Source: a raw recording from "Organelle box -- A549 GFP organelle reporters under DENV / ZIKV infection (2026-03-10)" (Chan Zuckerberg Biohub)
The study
Live A549 human lung adenocarcinoma cells, each well carrying one GFP-tagged organelle marker, were imaged in 3D every 6 h on a spinning-disk confocal, in two uninfected wells, one Dengue-infected well and one Zika-infected well.

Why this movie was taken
It is one field of well D3 (Zika virus; 15 fields with this marker) in a systematic collection pairing organelle reporters with label-free imaging; it was not chosen for what it shows. Left: GFP-tagged ACTB, a marker for the actin cytoskeleton, as the archive's maximum projection, which may not span the cells' whole depth; gamma 0.7, and the brightest parts can saturate. Right: label-free phase reconstructed from brightfield, one plane. 0.353 µm per pixel. Four frames, at 0, 6, 12 and 18 h after the first; filming began a few hours after virus was added, exact delay and dose not given. No channel reports which cells are infected. Cells can move, divide or detach unseen between frames. Display contrast is fixed across the set; bleaching, drift and focus are uncorrected. Fields of one well may overlap and are not independent replicates.

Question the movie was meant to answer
Do the actin reporter's distribution and brightness, and cell shape and number, change over 18 h in a Zika-exposed well, and how does this compare with the uninfected and Dengue wells?

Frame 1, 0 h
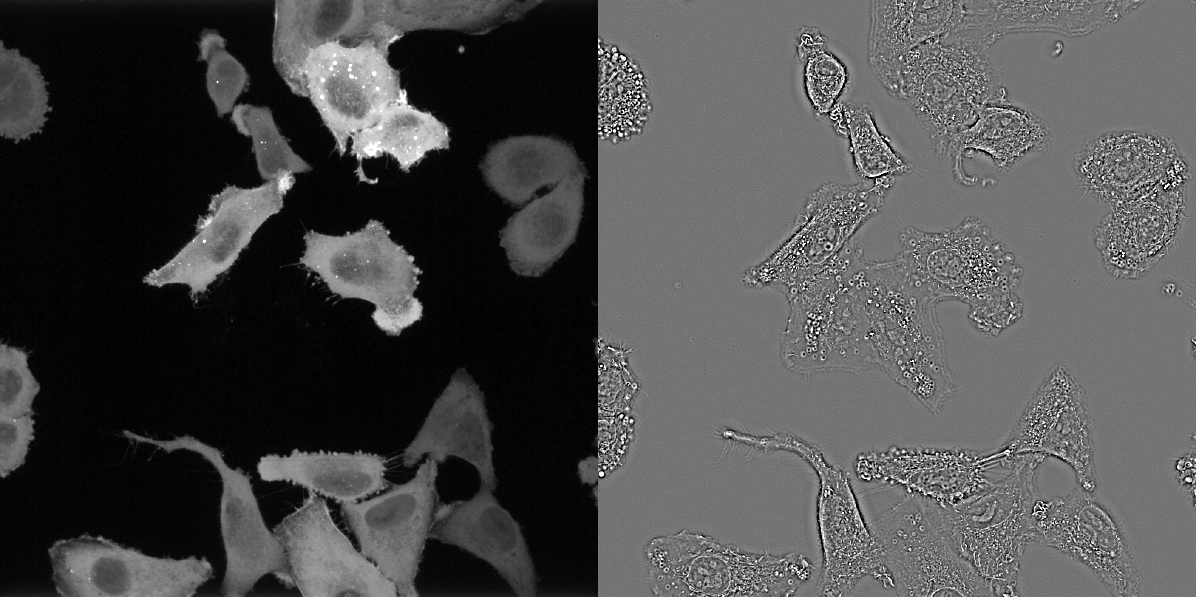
These A549 lung epithelial cells carry GFP-tagged β-actin, which joins the endogenous pool cycling between soluble monomers and filaments. Filament assembly and turnover at the cortex push out lamellipodia, ruffles and filopodia, while myosin contraction retracts the rear. In other work, Zika virus enters by endocytosis, replicates on remodelled ER membranes over roughly a day and can reorganise the cytoskeleton. The later frames will test whether actin distribution, cell shape or cell number changes during that period.

Most cells are now attached and spread, in loose clusters with free space to migrate into. Much of the reporter is diffuse in the cytoplasm and weaker over the nuclei, as expected with a large unpolymerised pool, and few stress fibres are resolved. Actin concentrates in a broad protrusion on the central cell, probably a ruffling lamellipodium, and in fine spikes that could be filopodia or retraction fibres. A lower cell has a long, thin process, perhaps a trailing tail.

Expression varies widely: two or so flat cells beside the central one appear in phase but have almost no GFP. The brightest cells contain round puncta, possibly reporter aggregates or actin-coated vesicles. Infection cannot be read from any of these features, and this early no clear cytopathic damage is evident.

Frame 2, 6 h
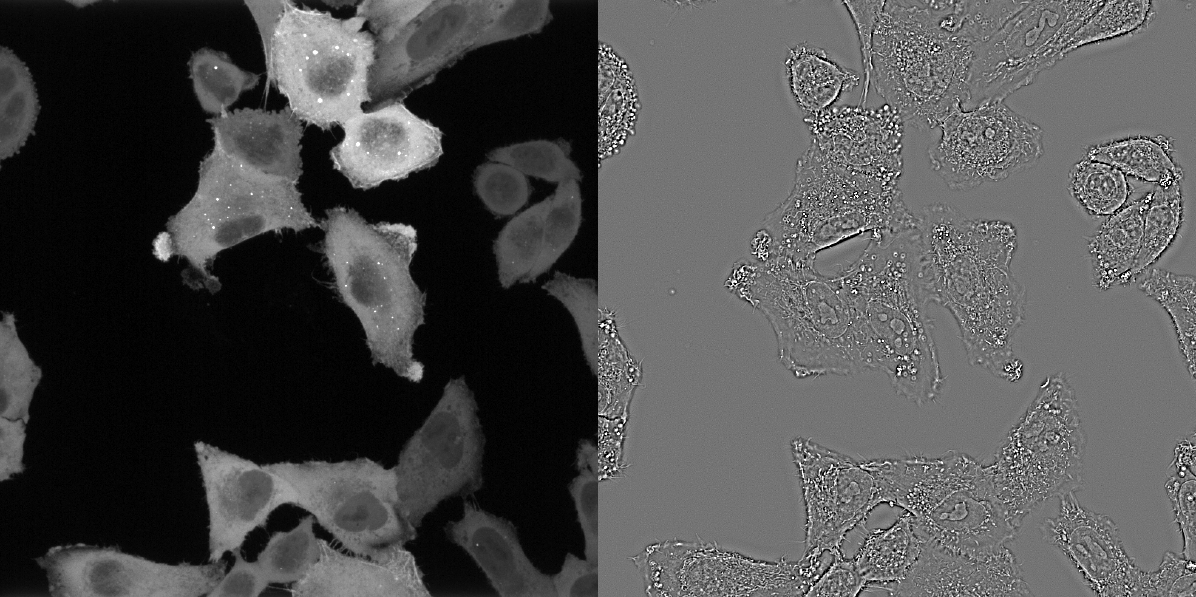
Over these 6 h the cells stayed motile and kept rebuilding their actin cortex, with no clear sign of damage. The central cell elongated and lost its broad protrusion. Actin-rich patches now sit on its flank and at its narrow lower tip, as expected if assembly shifts between sites, though which end leads is unclear. Its left neighbour, spindle-shaped before, probably became the wide cell now pressed against a dimmer one; its nucleus, an oval before, is now long with a shallow notch. The long process below is gone, which fits a retracted tail, although six hours makes identities there uncertain.

Actin puncta are redistributing, with no uniform loss. Large ones in the two brightest cells fell from about 15 to 10, while small ones became more conspicuous in the left neighbour and the central cell, perhaps because those cells flattened or formed new actin-coated vesicles. The lower bright cell has smoother margins with thin cortical actin bundles, perhaps from flatter spreading.

The isolated pair at right is now about four smaller, similarly dim cells. Both probably divided unseen, though arrivals are possible. Together, continued spreading and probable division argue against widespread early toxicity, but do not show which cells are infected.

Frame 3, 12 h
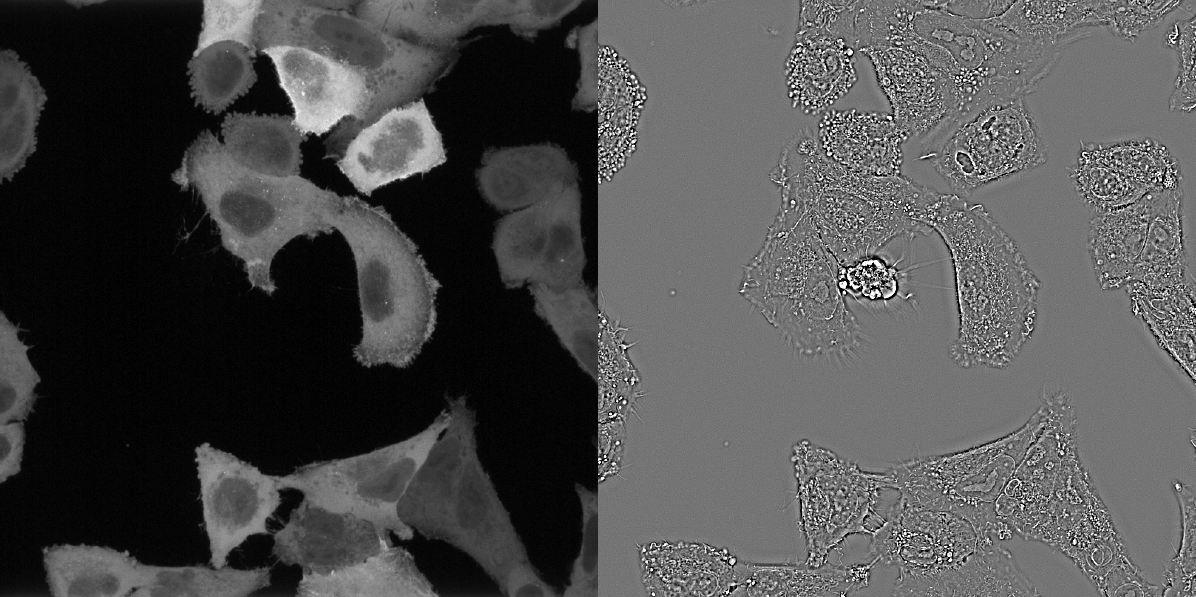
Cells are still polarising, migrating and probably dividing, but one cell now shows the first likely damage. The central cell has become a crescent: actin-rich ruffles line its convex edge, while its concave side is smooth and lies close to the nucleus. Assembly has probably spread from the earlier flank patch into one broad front, with myosin tension holding the opposite edge as an arc between adhesions. One end now joins its left neighbour.

One of the two nearly GFP-negative cells has apparently rounded into a compact, lobed body with radiating retraction fibres, while the other stays spread. The lobes favour apoptotic blebbing over mitosis, though a single frame cannot settle it. Its actin is unreported, and a viral cause is unproven.

Three very bright cells stand where there were two, and a dim lower cell has given way to two nuclei separated by a fine border; both fit unseen division, though arrival or fusion is possible.

Actin puncta have thinned in several cells, from dispersal, turnover or a shift in imaged depth. The lower bright cell now excludes reporter from an irregular area around its nucleus, and a ring-like body in phase sits at one end, possibly a vacuole. Similar ring-bounded bodies, roughly 6-8 µm across, have appeared in the dim lower cells. Zika infection produces many vacuoles in neural progenitors [PMC7697661], but vacuoles also have other causes.

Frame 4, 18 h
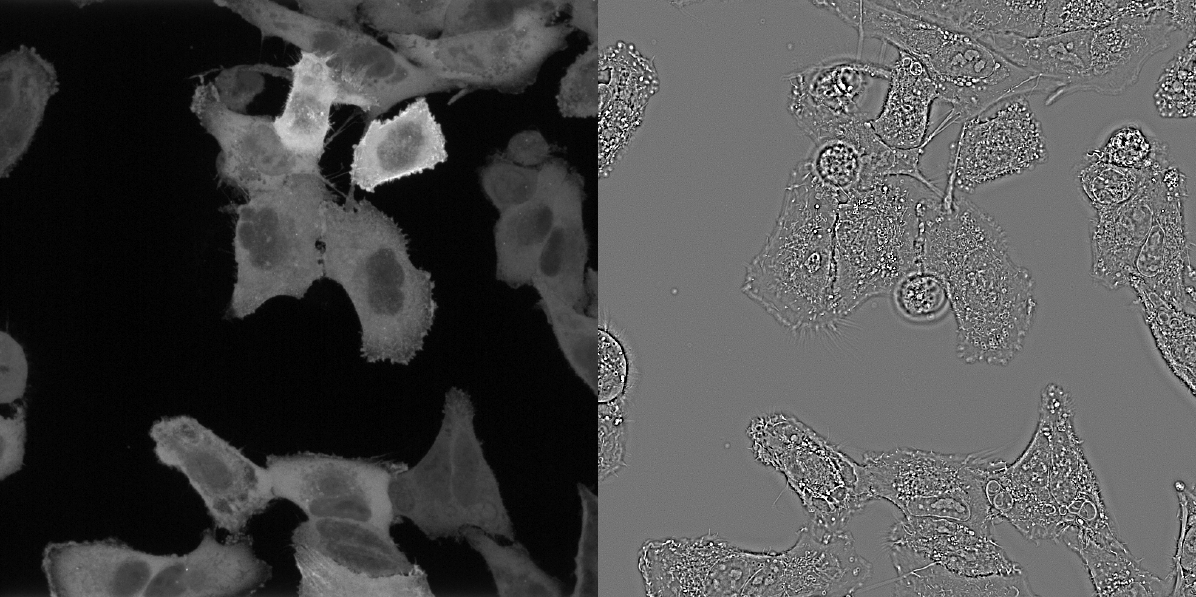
The cells are broadening their contacts while several round up, for more than one probable reason. The crescent cell and its left neighbour have widened, and their narrow contact at 12 h is now a straight border with small gaps, probably an immature cell-cell junction. Ruffles on the crescent's convex edge have thinned to short spikes, so protrusion there has slowed; that edge faces away from the contact, so contact inhibition alone does not explain it. Reporter-poor nuclear areas, ovals at 12 h, are now lobed in both cells. Nuclear deformation, overlap or failed cytokinesis could explain this. Zika builds a compartment beside the nucleus in other cells [PMC13517270], but infection is not reported here.

The lobed body is gone from its place, and a smooth, nearly GFP-negative sphere nearby may be the same cell. The sphere above the left neighbour carries weak reporter, so it is more likely one of the dim labelled cells. At the left edge, a large smooth sphere keeps its reporter but excludes it from a narrow central bar, as aligned chromosomes would, which favours mitosis. The rounded cell on the right group is granular with fragments beside it, which fits loosening or death; the group still holds about four cells.

The lower bright cell's ring is gone and its nuclear outline is cleaner. Vacuole-like change nevertheless persists elsewhere: rings remain in the dim lower cells and appear in a narrow bright cell, and reporter-poor pockets now mark cells in the upper and lower groups. Most cells remain spread, so widespread cytopathic collapse is not evident by 18 h. In another study, A549 rounding began near 24 h after Zika infection, later at lower dose [PMC9431523].

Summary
A549 cells move by assembling actin beneath protruding edges while myosin contraction pulls in other edges, drawing on a soluble actin pool that fills much of the cytoplasm here. At 0 h the cells were already spread, with ruffles, fine spikes and, in the brightest cells, large actin puncta. By 6 h the central cell had elongated and lost its broad protrusion, and the isolated pair had become about four cells, probably by unseen division. By 12 h the central cell was a crescent with a ruffled convex edge, touching its neighbour at one end; a nearly GFP-negative cell had apparently become a lobed, rounded body, and ring-bounded, vacuole-like bodies had appeared in several cells. By 18 h the crescent's contact had lengthened into a gapped border, its ruffles had thinned to short spikes, and several rounded cells were present: one probably mitotic, one granular and possibly dying. The lobed body could have been apoptotic, but a smooth, nearly GFP-negative sphere at 18 h keeps simple rounding possible. Most cells stayed attached and spread throughout.

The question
This movie answers partly. Actin distribution changed clearly: protrusions relocated (0 to 12 h), large puncta in the brightest cells fell from about 15 to 10 by 6 h and 4 by 12 h, and a contact border lengthened (12 to 18 h). The reporter dimmed: typical intensity fell about 30% over 18 h, and about 40% in the central cell and its left neighbour; the brightest cells dimmed less. Shape changed continually, with more rounding at 12 and 18 h. Local number rose in the right group by 6 h, but movement across the edges prevents a reliable total. No widespread collapse appeared.

Two uninfected fields, one Dengue field and two other Zika fields give limited context. Typical reporter intensity held within about 10% in the uninfected fields, fell about 10% in the other Zika fields and about 20% in the Dengue field, so bleaching alone is an unlikely explanation, though spreading, expression and changing cell mix remain. Puncta did not decline clearly in the other Zika fields or the uninfected ones, so their loss is not a consistent Zika effect. Lobed or multiple nuclei and rounding also occur uninfected. Blebbed or granular rounded cells appeared at 12 to 18 h in the Dengue and both Zika fields but not in the uninfected two. That fits virus-associated damage, but so few fields, with infection unreported, cannot establish it.

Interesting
1. Ring-bounded bodies roughly 6-8 µm across and reporter-poor pockets appeared in several cells at 12 to 18 h. Similar rings occur at 18 h in another Zika field and the Dengue field, but were not evident in the two uninfected ones. Vacuoles from the endoplasmic reticulum, engulfed fluid or enclosed cells are possible; Zika produces vacuoles in other cells [PMC7697661]. Moderate confidence in the appearance, low in cause. Test with an ER marker, fluid-phase dextran and viral envelope staining, counted blind across all fields.

2. Reporter-poor nuclear areas, mostly ovals early apart from one notched nucleus at 6 h, looked lobed or paired at 18 h in both central cells and perhaps in the lower group. This could mean failed cytokinesis, deformation or overlapping cells, and is not specific because uninfected fields contain lobed and multiple nuclei. Moderate confidence in the appearance, low in cause. Test with a DNA dye, lamin and viral envelope staining, and frequent imaging, against uninfected cells.

3. Two smooth spheres at 18 h lie near the former lobed body, but differ: one is nearly GFP-negative and may be that cell, while the other carries weak reporter. Their unequal reporter makes them unlikely to be sisters. Moderate confidence that they are different cells, low in their fate. Test with imaging every 10 minutes, a caspase reporter and phospho-histone H3.

